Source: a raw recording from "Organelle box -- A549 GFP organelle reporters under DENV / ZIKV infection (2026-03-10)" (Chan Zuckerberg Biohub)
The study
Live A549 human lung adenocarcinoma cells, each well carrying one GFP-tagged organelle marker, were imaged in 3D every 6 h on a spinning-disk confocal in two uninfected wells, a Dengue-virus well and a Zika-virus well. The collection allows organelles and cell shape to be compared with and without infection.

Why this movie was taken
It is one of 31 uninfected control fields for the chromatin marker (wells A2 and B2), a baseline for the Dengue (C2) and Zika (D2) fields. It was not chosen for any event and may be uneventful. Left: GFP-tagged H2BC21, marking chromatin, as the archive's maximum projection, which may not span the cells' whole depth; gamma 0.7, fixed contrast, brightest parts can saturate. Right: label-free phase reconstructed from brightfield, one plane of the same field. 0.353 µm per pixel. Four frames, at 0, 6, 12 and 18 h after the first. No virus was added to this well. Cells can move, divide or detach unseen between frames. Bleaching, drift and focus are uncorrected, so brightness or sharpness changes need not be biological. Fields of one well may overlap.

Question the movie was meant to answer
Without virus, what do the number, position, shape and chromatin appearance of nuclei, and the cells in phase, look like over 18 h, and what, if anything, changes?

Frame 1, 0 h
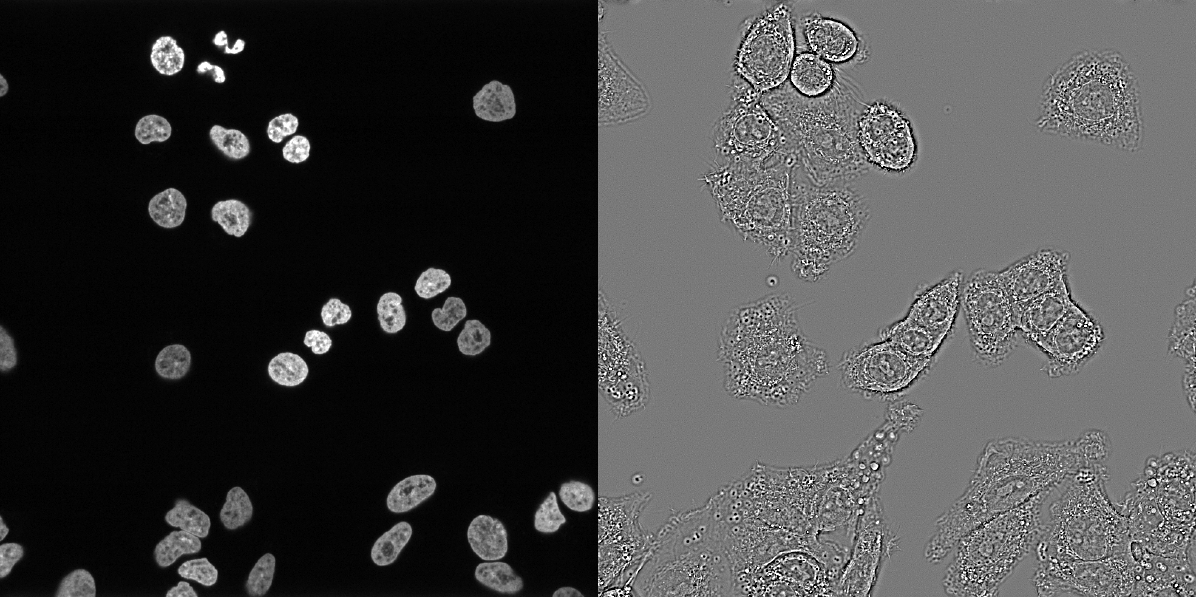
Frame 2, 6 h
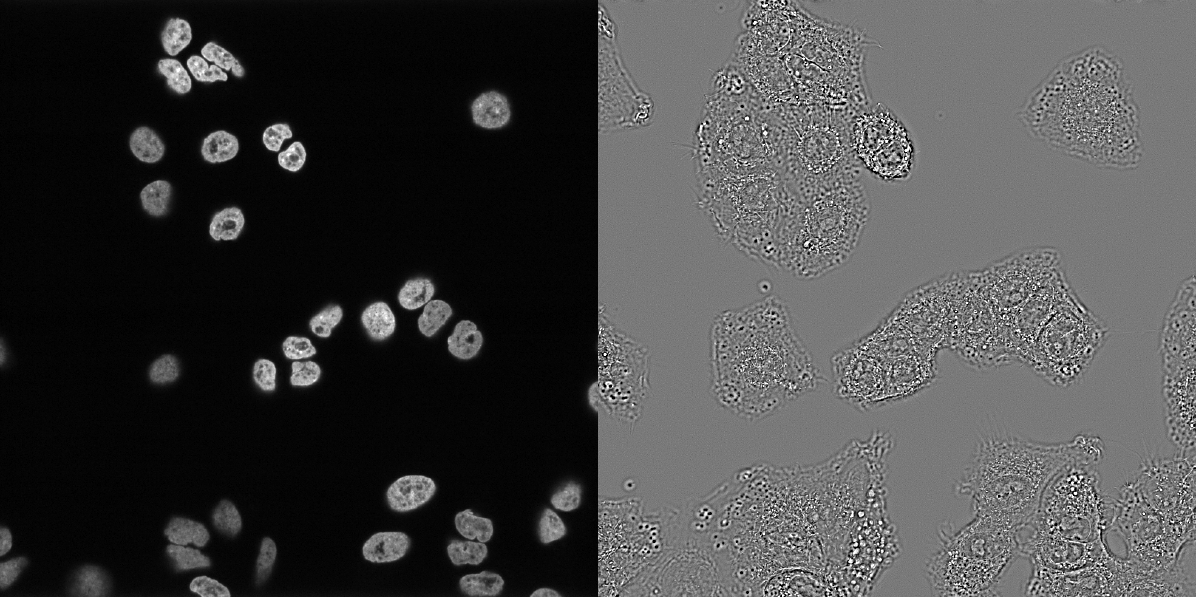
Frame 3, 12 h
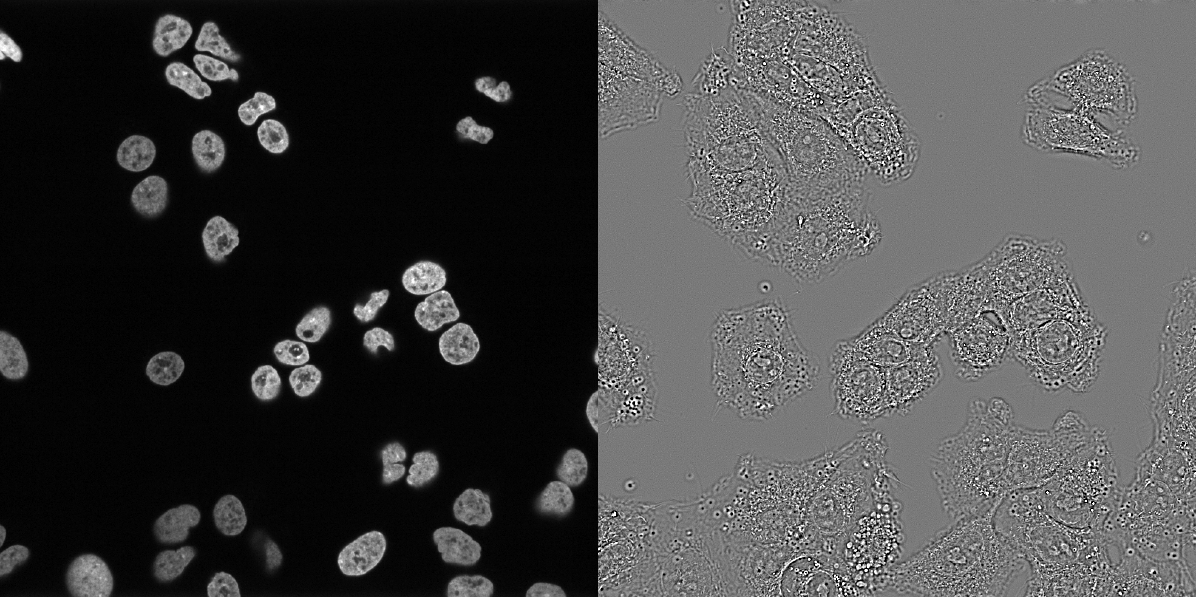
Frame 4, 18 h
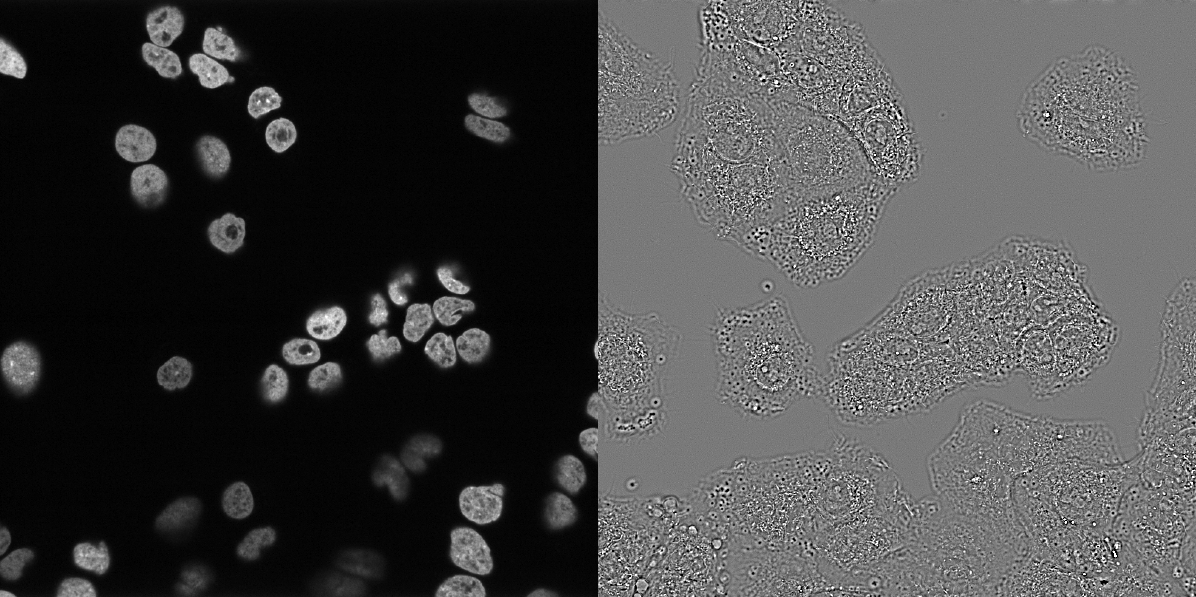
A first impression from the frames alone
Deeply clefted two-nucleus cell regains a single outline: possible late furrow regression. Frames: one nucleus at 6 h; two nuclei in lobes joined by a narrow waist at 12 h; two smooth, closely parallel nuclei inside one spread outline at 18 h, with no clear border between them. Inference: cytokinesis may have failed after deep ingression, giving a binucleate cell, or separated sisters may have re-adhered with a border that phase does not resolve. Having no other neighbours makes this the cleanest candidate in the field.

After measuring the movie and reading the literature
Dividing cell regains one outline, possibly stays binucleate
One lone uninfected lung cancer cell had two nuclei and a deep pinch at 12 hours, and 6 hours later the nuclei lay almost touching inside one smooth outline; the split may have failed, but these images cannot rule out two sister cells pressed together.

The tests that would decide this cell, a membrane or midbody marker, frames minutes apart or its next mitosis, cannot be run on the record. The border test that could be run is not decisive.

What is seen, in 1 cell: alone at the upper right, it has one nucleus at 0 and 6 h, two equal nuclei of 91 µm² at 12 h, and two smooth near-parallel nuclei at 18 h. The nuclear centres approach from 16.4 to about 7.7 µm, leaving 0.7-1.0 µm between them, and the deep clefts disappear. A mitosis between 6 and 12 h is inferred.

What happened to the cytoplasm is open. At 12 h the waist is broad, about 5-14 µm depending on threshold, although both nuclei look like interphase nuclei. Furrows in hepatocyte organoids closed within two 5-min frames, so a broad granular bridge suggests cytokinesis that stalled or was reversing. At 18 h the line score between the nuclei is at its null (3.74 against a median of 3.66) and among the lowest 10-15% of 60 close pairs.

Against this, the test exceeds its null in only 35 of those 60 pairs, lines are weak throughout the 18 h frame, and it fires in a cell that looks binucleate, so it cannot separate nuclear edges from membranes. At 12 h a line runs along both notch edges and weakens, without vanishing, in the waist: two finished sisters in contact would look like this. Sisters flatten together readily here; the telophase pair in this movie lies in one sheet 6 h later. The upper nucleus at 18 h is soft-edged, so a sloping border could be missed. GFP is a maximum projection and phase is one plane: they could not create two nuclei, but they could hide a border or make nuclei at different heights look closer.

0 of 5 other movies show the sequence. A ZIKV_7 cell is similar but has a line between its nuclei; an uninfected1_12 pair keeps its nuclei apart.

The record has no paper and does not mention division. The nearest paper opened, PMC11090133, shows late furrow regression giving binucleate human cells with membrane markers. PMC13147676 reports spontaneous cytokinesis failure in mouse fibroblasts. Mistaking neighbours for a binucleate cell is a stated problem (PMC11755469, abstract). I put failed cytokinesis at 45% (regression specifically 30%) and separated sisters at 45%. Nothing new remains beyond one unproven instance in A549.

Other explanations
(1) Completed division, sisters touching at the waist at 12 h and re-adhered or overlapping at 18 h with an unresolved border: about 45%. For: the telophase pair in the main movie lies in one sheet 6 h later; sharp notch edges and a weakened but present line in the waist at 12 h; soft upper nucleus at 18 h; 5-15% of nuclei per movie have a neighbour within 1.1 µm (rough). Against: no line at 18 h, although 35 of 60 close pairs give one. (2) Completed division then true sister-cell fusion: about 3%; nothing here separates it. (3) Already binucleate, or an arriving neighbour: about 2%; one nucleus at 0 and 6 h, empty surroundings and equal GFP argue against. (4) Artefact for the whole sequence: about 2%; maximum grey below 255 in this cell's nuclei at every time, and GFP and phase agree. The remainder is unassigned. The APPARENT LACK OF A BORDER, as opposed to the sequence, could well come from the single phase plane.

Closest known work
Nearest opened: PMC11090133 (opened, passages): live human hepatocyte organoids, 5-8% of M phases give one binucleate daughter, with late regression after furrow ingression. Same: deep furrow, then one two-nucleus outline. Differs: membrane and tubulin markers and 5-min frames prove it there; programmed endomitosis, another cell type. PMC13147676 (opened, passages): spontaneous cytokinesis failure among routes to genome doubling in mouse fibroblasts, 20-min time-lapse. PMC4910772 (opened, passages): nanotube-induced binucleation in MDA-435 cells, none reported among 232 untreated cells. Abstracts only, not opened: PMC5192180 (abscission-checkpoint failure giving a binucleate outcome) and PMC11755469 (two neighbours mistaken for one binucleate cell, which is the main rival). Left as new: nothing beyond one unproven instance in an untreated A549 reporter cell.

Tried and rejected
Oriented line filter plus minimal path as a border detector: rejected as a deciding test. It finds visible lines, fires where nuclei abut in a cell that looks binucleate, misses a line visible by eye in the ZIKV_7 pair at 6 h (4.7, within its null), and exceeds all null paths in only 35 of 60 close pairs. Fixed-threshold GFP segmentation merged the nuclei at 18 h; a higher threshold separated them. Summed GFP as DNA content: not used, because of projection and focus. Whole-cell phase defocus at 18 h: not supported, fine-to-mid texture ratio 1.54 against 1.58 at 12 h and 1.45 at 6 h, but this ratio is sensitive to noise.

